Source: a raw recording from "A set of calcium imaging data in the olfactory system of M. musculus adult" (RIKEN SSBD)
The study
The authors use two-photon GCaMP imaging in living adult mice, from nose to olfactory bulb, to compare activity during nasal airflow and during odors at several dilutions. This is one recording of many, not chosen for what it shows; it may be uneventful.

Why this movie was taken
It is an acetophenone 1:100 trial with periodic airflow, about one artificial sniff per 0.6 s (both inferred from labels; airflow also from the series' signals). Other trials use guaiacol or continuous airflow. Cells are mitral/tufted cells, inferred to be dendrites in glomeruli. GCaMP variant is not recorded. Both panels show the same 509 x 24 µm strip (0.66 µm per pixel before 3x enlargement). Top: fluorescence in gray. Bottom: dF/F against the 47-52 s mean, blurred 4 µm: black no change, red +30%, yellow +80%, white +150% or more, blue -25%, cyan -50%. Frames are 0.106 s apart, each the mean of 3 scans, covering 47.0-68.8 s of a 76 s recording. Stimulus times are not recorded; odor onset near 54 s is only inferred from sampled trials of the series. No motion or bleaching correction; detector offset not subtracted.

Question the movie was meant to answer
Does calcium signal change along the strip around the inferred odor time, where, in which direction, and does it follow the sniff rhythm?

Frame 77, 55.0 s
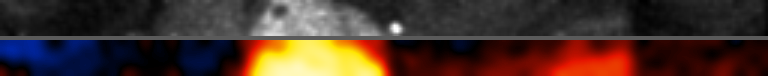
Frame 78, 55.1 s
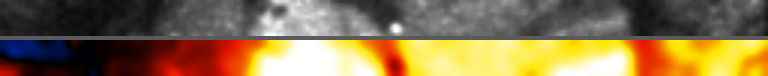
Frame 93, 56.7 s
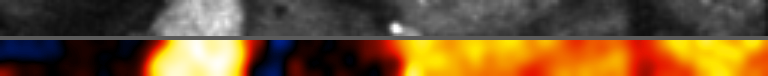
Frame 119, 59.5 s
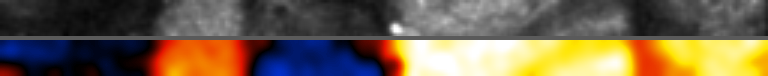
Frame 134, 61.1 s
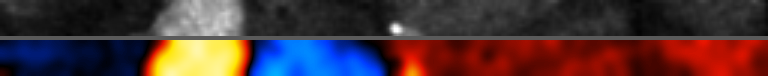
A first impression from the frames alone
The first glomerulus to respond to the probable odor is the only one silenced, for at least 8 s. Seen: mitral/tufted calcium here rises first (over 100% at 55.0 s) and is at the top of the scale by 55.1-55.7 s. It shrinks sniff by sniff to its mean by 59.4 s, then stays about 35% below with almost no cycles from 61.1 to 68.8 s. The near end and the brightest glomerulus cycle again with airflow, so airflow has not stopped. Known: receptor neurons adapt, and strong odor can push them into depolarization block. Inference: the most sensitive receptor input fails first and stays refractory. Lateral inhibition is a weaker explanation for the long silence, because the neighbours are no longer strongly excited. The notes report the same sequence in a second acetophenone trial.

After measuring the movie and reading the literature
After an odor, one glomerulus ignores airflow for seconds
In one mouse's olfactory bulb, the glomerulus that answered acetophenone first in 3 of 3 trials faded during the odor and, in both trials with sniff-like air puffs, then showed no puff response for the remaining 7 to 8 seconds of the movie; the cause was not measured.

Each air pulse through this mouse's nose raises calcium in most glomeruli in view. The question is what a strong odor does to that response in the glomerulus that answers first. The limits come first: receptor axons, glutamate, dilutions and a no-odor trial are not in these movies, so the cause is untested, and all six movies show one field in one animal.

The sequence itself is real. The gap-bearing glomerulus, B, rises first in 3 of 3 acetophenone trials and in 0 of 3 guaiacol trials. Its lead of 60-70 ms is less than one frame. In movie 123 its peaks fall from 3.6 times baseline to below baseline within about ten sniffs, while C and D lose about a fifth and E about a third. It then stays about 35% below baseline to the end, and its airflow rhythm falls from 16.5% to the noise, 0.3-0.4%. The brightest glomerulus regains 12.7% and the near end 8.4%, so air pulses continued. Averaging, color scale or drift could not remove the rhythm from B alone. The loss repeats in 124. Under continuous flow, in 122, B drops and recovers.

'The only one silenced' is wrong. Across the three periodic trials, 11 of 15 region-trial pairs keep less than half of their rhythm in the first seconds and 7 of 15 later. B is the most extreme each time. This includes guaiacol 128, where B was not first and did not fade early. So the drop below baseline accompanies acetophenone, but the rhythm loss does not need the earliest response, and may reflect a vulnerable glomerulus.

I lean to adapted or exhausted receptor input, about 50%. B reaches the same absolute brightness after all three acetophenone trials despite different baselines, as if its drive were gone. Published work links suppressed mitral/tufted calcium to reduced glutamate, places habituation in the periphery, and ties basal activity to airflow. Against it, rhythm loss does not follow odor response size over all 15 pairs (rho -0.26), and its link with fading depends on B. Inhibition within B is the main rival. Lateral inhibition is less likely but not excluded, because two candidate sources respond more to acetophenone than to guaiacol.

The nearest paper I opened, PMC8059884, reports strong adaptation of glomerular glutamate at high concentration. What I did not find there is complete loss of the airflow response for seconds after odor. The likely source paper was unavailable and may plot it. I call this a new case of a known kind. The decisive test is axon calcium and glutamate in B during the silence, with dilutions and a no-odor trial.

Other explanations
1. Inhibition within B (presynaptic or periglomerular) or slow mitral/tufted after-hyperpolarization: about 25%. For: models and imaging link sensitivity to larger high-dose drops through inhibition (PMC11908152); would also allow rhythm loss in 128. Against: must outlast B's own excitation by 8 s with rhythm at the noise floor (inference).
2. Lateral inhibition: about 12%. For: D and A respond more to acetophenone than guaiacol (gray peaks +425 vs +240%, +226 vs +91%), and A, the adjacent one, rises while B fades, so the guaiacol trials do not exclude them as sources. Against: C and E are driven at least as strongly by guaiacol (+386 and +576%, against +375 and +496%) without suppressing B; B's silence continues after all have ended; the near end in 123, weakened only during odor, resumes at once.
3. Lingering odor acting on B's receptor (inhibitor, or saturating tonic agonist): about 10%. For: B decays slowly after guaiacol in all three guaiacol movies while losing rhythm in 128; recovery is seen under continuous flow. Against for acetophenone: a still-active agonist should not leave calcium at its floor unless firing has failed.
4. Movement, bleaching, stopped airflow or processing: about 3%.
Could the processing create it? Averaging 3 scans and interpolating limits the lead to sub-frame precision but cannot produce the loss: the same average shows A's and the near end's rhythm. The baseline window and color scale change percentages, not the lost rhythm. The excerpt ends at 68.8 s, so full duration in 123 and 124 is unseen. A 24-um strip at one depth may miss part of a glomerulus.

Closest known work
Nearest opened: PMC8059884. Same: mouse mitral/tufted tufts; strong adaptation at high concentration in some glomeruli; suppression accompanied by reduced glutamate; receptor-neuron adaptation named as a possible cause. Differs: passages read do not describe loss of airflow rhythm after the odor. Left as new: complete loss of the airflow response for seconds after odor in the first responder.
PMC4585128 (opened): 30-s odor lowers later odor responses for minutes, peripheral. Differs: partial, fairly uniform, tested with odor, not airflow.
PMC11908152 (opened): high-dose drops tied to sensitivity and inhibition; authors say not rapid adaptation.
PMC13116878 (opened): basal glomerular activity driven partly by airflow.
PMC5890244 (opened): acetophenone is an M72 ligand; analysis restricted to the first sniff. B's receptor is unknown.
PMC6666444 (Lecoq 2009; not open; known only through PMC4585128): fast peripheral adaptation at high odor concentration; may be the closest for the fading.

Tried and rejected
Rejected: 'only glomerulus silenced' (11 of 15 pairs lose over half of their rhythm at first). Withdrawn: my own idea that rhythm loss is graded by odor response. Without B it looks so (rho -0.73, p 0.007, 12 pairs), but B breaks it (rho -0.26, p 0.35, 15 pairs); the pairs are repeats of the same glomeruli, so these p values are only descriptive. Weakened: the guaiacol test against lateral inhibition, because D and A respond less to guaiacol. Rejected: drift, duplicated frames and bleaching (recovery in 122). The dark strip beside D lights up with its neighbors and cannot serve as an offset control. E's weak rhythm (2-3%) was left out. A check opened an unrelated paper and is not used; a check was refused.

